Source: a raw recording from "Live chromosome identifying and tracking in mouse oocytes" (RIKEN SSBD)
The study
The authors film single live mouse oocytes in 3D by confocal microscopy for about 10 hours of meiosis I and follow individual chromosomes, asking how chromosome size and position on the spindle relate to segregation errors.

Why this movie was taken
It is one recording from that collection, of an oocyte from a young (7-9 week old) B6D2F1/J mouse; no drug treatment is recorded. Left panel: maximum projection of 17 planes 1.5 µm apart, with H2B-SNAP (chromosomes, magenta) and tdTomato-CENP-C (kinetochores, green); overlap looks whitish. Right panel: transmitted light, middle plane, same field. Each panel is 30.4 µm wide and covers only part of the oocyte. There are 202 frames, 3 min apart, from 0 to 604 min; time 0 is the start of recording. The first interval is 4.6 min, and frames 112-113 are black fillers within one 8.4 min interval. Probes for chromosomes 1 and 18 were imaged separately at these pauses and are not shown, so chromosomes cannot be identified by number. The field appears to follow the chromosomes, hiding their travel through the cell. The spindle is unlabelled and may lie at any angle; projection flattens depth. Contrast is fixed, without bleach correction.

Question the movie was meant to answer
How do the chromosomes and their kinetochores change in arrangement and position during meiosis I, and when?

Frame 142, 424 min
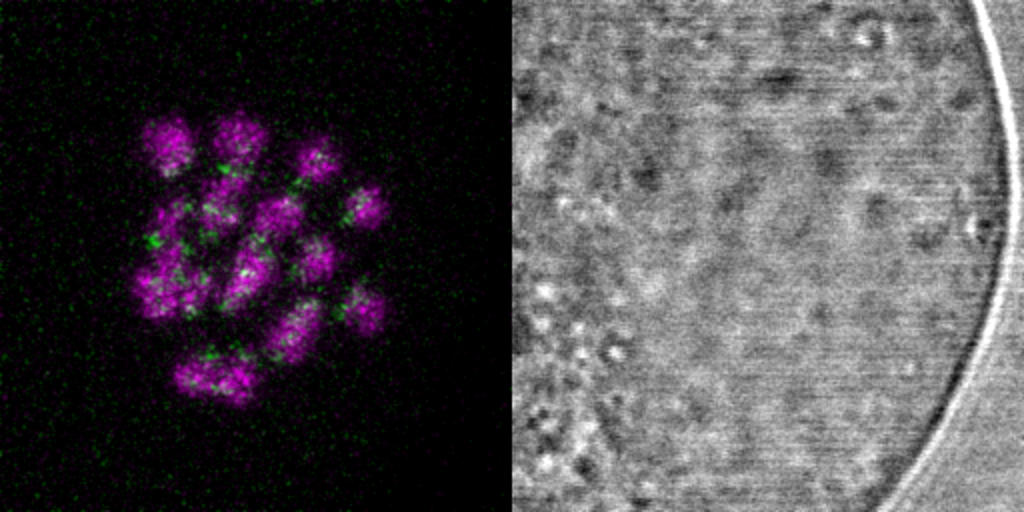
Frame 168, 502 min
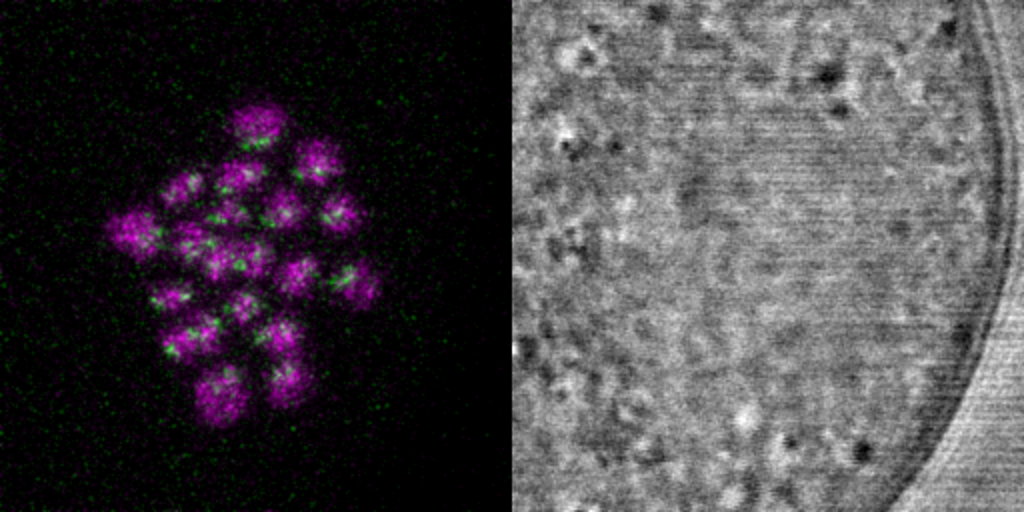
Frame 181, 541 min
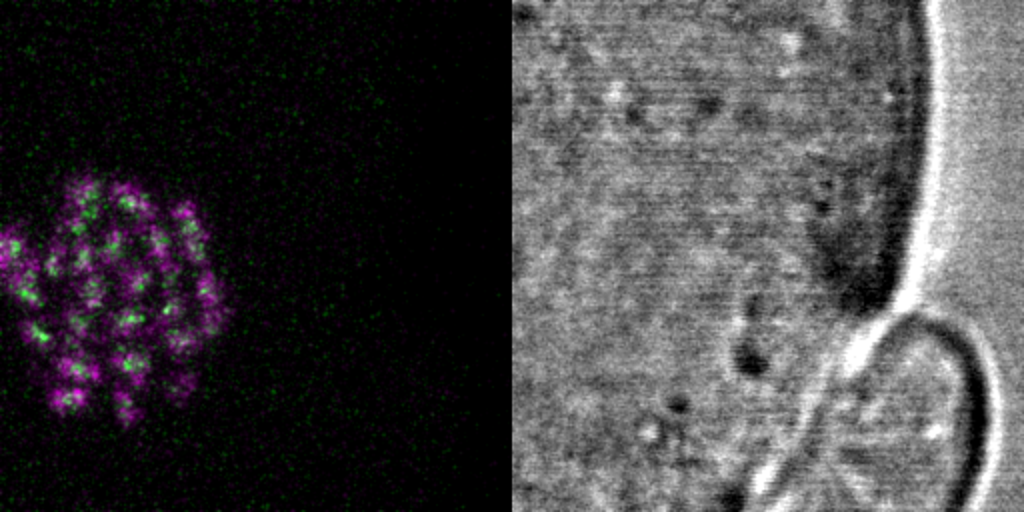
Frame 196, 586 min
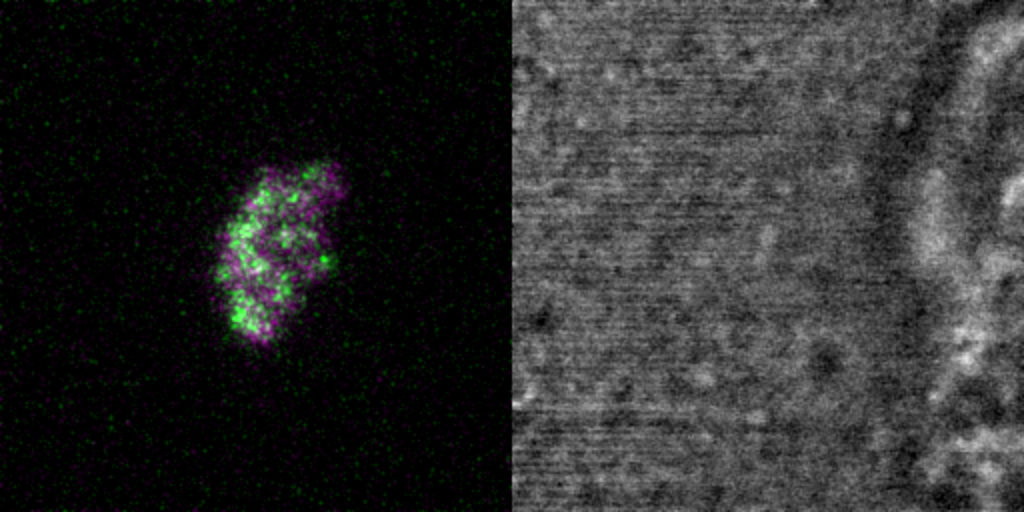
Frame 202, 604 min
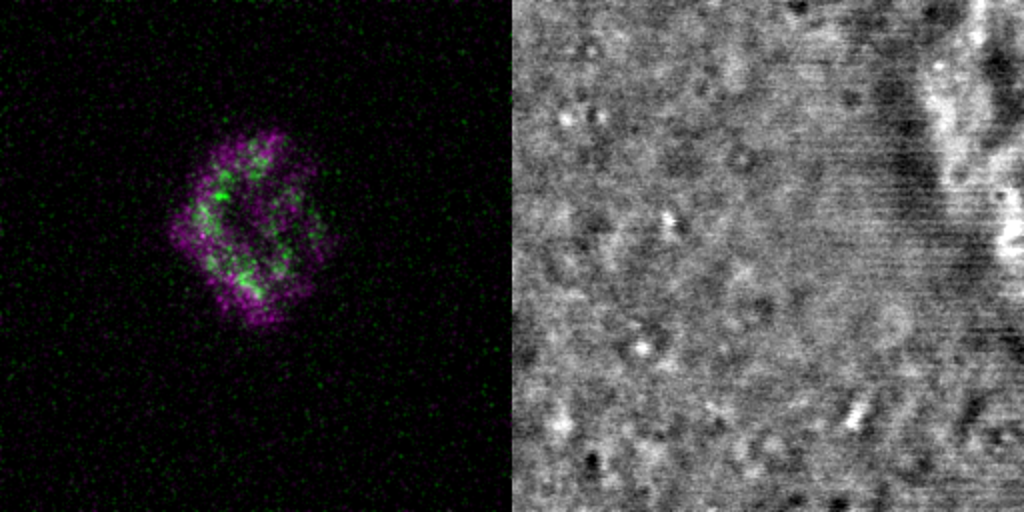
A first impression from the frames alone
Homologue separation may be uneven: some rim bivalents stay large when the inner ones have already become small. Seen: at 535 min most inner bodies are small and dim with CENP-C over them. The body isolated on the flank facing the oocyte interior and one at the top stay larger and richer in H2B, and a few at the lower rim are slender and lie in the image plane. The flank body sits where a large rim body sat from about 481 to 517 min. Known: separase normally acts on all bivalents within minutes, but pulling homologues apart also requires resolving chiasmata along the arms. Inference: large or peripheral bivalents may separate a few minutes after central ones, which bears directly on whether size and spindle position affect errors. A rim bivalent seen at a different tilt, or two overlapping homologues, could look the same. Only one or two frames capture it.

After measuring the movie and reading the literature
Do rim chromosome pairs separate late? Undecided
When this mouse egg cell starts to pull its chromosome pairs apart, 17 of 20 pairs fade clearly within the same three minutes, including the isolated large one at the edge; three edge pairs do not, but a flattened view of one frame cannot show whether they really separate later.

The test that would settle this, the 3D distance between homologous kinetochores in each bivalent, cannot be run: the movie is a maximum projection, of one oocyte, and only one anaphase frame (535 min) is still resolvable end-on.

In this young mouse oocyte all twenty bivalents can be told apart at 526-532 min. At 535 min thresholded H2B drops by about a third within one interval, without saturation or prior bleaching, and the polar body forms at 538-541 min. This is anaphase onset.

The first reader saw an isolated flank body and one at the top stay large. Matching each body to its own past splits the two. The flank body, like the large bottom one, was already among the three largest and drops to 0.70 of its H2B, against a mean of 0.67. Its kinetochore signal also moves from the edge of the chromatin to near its centre, as happens to some degree in 15 of 20 bodies. The top body, however, drops only to 0.85, within 2 SD of control scatter.

Overall 17 of 20 bodies drop clearly: all ten inner ones and seven of ten rim ones. The rim excess is 0.156 (95% 0.07-0.24). It is not a threshold effect: dimming metaphase frames uniformly gives at most 0.03, and a crude synchronous simulation at most 0.02. But it loses significance without five bodies (p=0.22), is not confirmed by half-max area or peak brightness (the first also misses the general fall), and metaphase frame pairs scatter by up to 0.13 in the opposite direction. Two of the three exceptions became longer or broader in the image plane, which fits tilt, but tilt as the cause is untested and elongation does not correlate with the ratio.

Size by itself is not shown to matter: no trend in all twenty (p=0.36), and the trend in seventeen (p=0.026) is of the kind that uniform dimming produces.

The record has no paper text, and the source, Takenouchi et al. 2024, is not readable here. The nearest paper opened, on Kif11, reports inner-outer differences in chromosome stretching before anaphase. I found none on rim-versus-inner order at anaphase I.

I conclude that most bivalents, including the reader's main example, respond in the same three minutes. A short lag of a few rim bivalents is possible (about 15-20%) but cannot be separated from projection and scatter.

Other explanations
1. Real short lag (3 min or less) of some rim bivalents: about 20%. For: 3 of 10 rim against 0 of 10 inner bodies fail to drop by 2 SD; difference 0.156, 95% 0.07-0.24. Against: 7 of 10 rim bodies do drop, flank and bottom included; p=0.22 without five bodies; half-max area and peak brightness do not confirm it; one frame, one oocyte.
2. Tilt or overlap in projection: leading account of the rim excess, but untested. For: exceptions 16 and 5 became longer or broader in the image plane (16: major axis 2.35 to 3.69 um; 5: 2.76 to 3.14); rim bodies were already tilted (kinetochore offset vs radius rho 0.55). Against: the simulation with tilt and convergence gave no comparable excess, and elongation does not correlate with the ratio (rho -0.17). CENP-C spread vs ratio (rho 0.74) vanishes in fixed discs, so it is not evidence.
3. Fixed-threshold bias: tested and largely excluded for the rim effect (0.005-0.028 of 0.156), but it could produce the size trend.
4. Matching and segmentation scatter: not excluded; metaphase pairs vary by -0.13 to +0.04.
5. Lasting failure of a bivalent to separate: no sign by 544-550 min.

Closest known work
Nearest: PMC12457643 (passages opened). Same: mouse oocyte MI, inner versus outer plate position matters. It cites Takenouchi 2024 for earlier stretching of inner chromosomes, and in Kif11 haploinsufficiency outer pairs fail to stretch. Differs: stretching before anaphase, not timing of homologue separation. Left as new, if real: a rim lag at anaphase onset.
- PMC4507009 (passages opened). Same lab; 17 planes at 1.5 um every 3 min, kinetochores tracked in 3D to anaphase I; no errors in 167 young oocytes. Differs: no rim-versus-inner timing in the passages read.
- PMC13192740 (passages opened). Anaphase-I lagging in 92.2% of juvenile and 15.1% of young adult oocytes, tied to cohesin. Differs: counted per oocyte, not by bivalent position.
- PMC12618256 (passages opened). Live REC8 removal from arms in anaphase I. Differs: no positional comparison in the passages read.
- PMC13175033 (passages opened). Fission yeast chromatid separation is narrow but not perfectly synchronous; one arm marker separates 30 s to over 3 min after the centromere; says similar narrow windows are seen in mouse oocytes. Differs: mitosis in yeast.

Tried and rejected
- Automatic watershed split large bodies and merged neighbours; replaced by 20 hand-placed seeds per frame.
- Thresholds 35, 45 and 60 all gave before/after rho 0.85-0.89 and radius rho 0.51-0.56.
- Fixed discs keep the radius trend (rho 0.42, 0.52, 0.57) and show flank, top and bottom retaining 0.96, 0.90 and 0.93 at 1.07 um, against a mean of 0.78. That goes against my reading, though discs smaller than the body miss loss of outer arms. A 1.6 um disc on the flank gives 210 to 168, 0.80, and may take in neighbours.
- CENP-C spread: mask-dependent, rejected. CENP-C peak counts: noisy.
- Synchronous simulation: crude, did not reproduce the rim excess.
- Uniform dimming of metaphase frames: does not produce the rim excess, does produce a size trend.
- Half-max area: insensitive to the mean fall.
- Saturation and bleaching: H2B maximum 186-232, not clipped; total steady before the step.

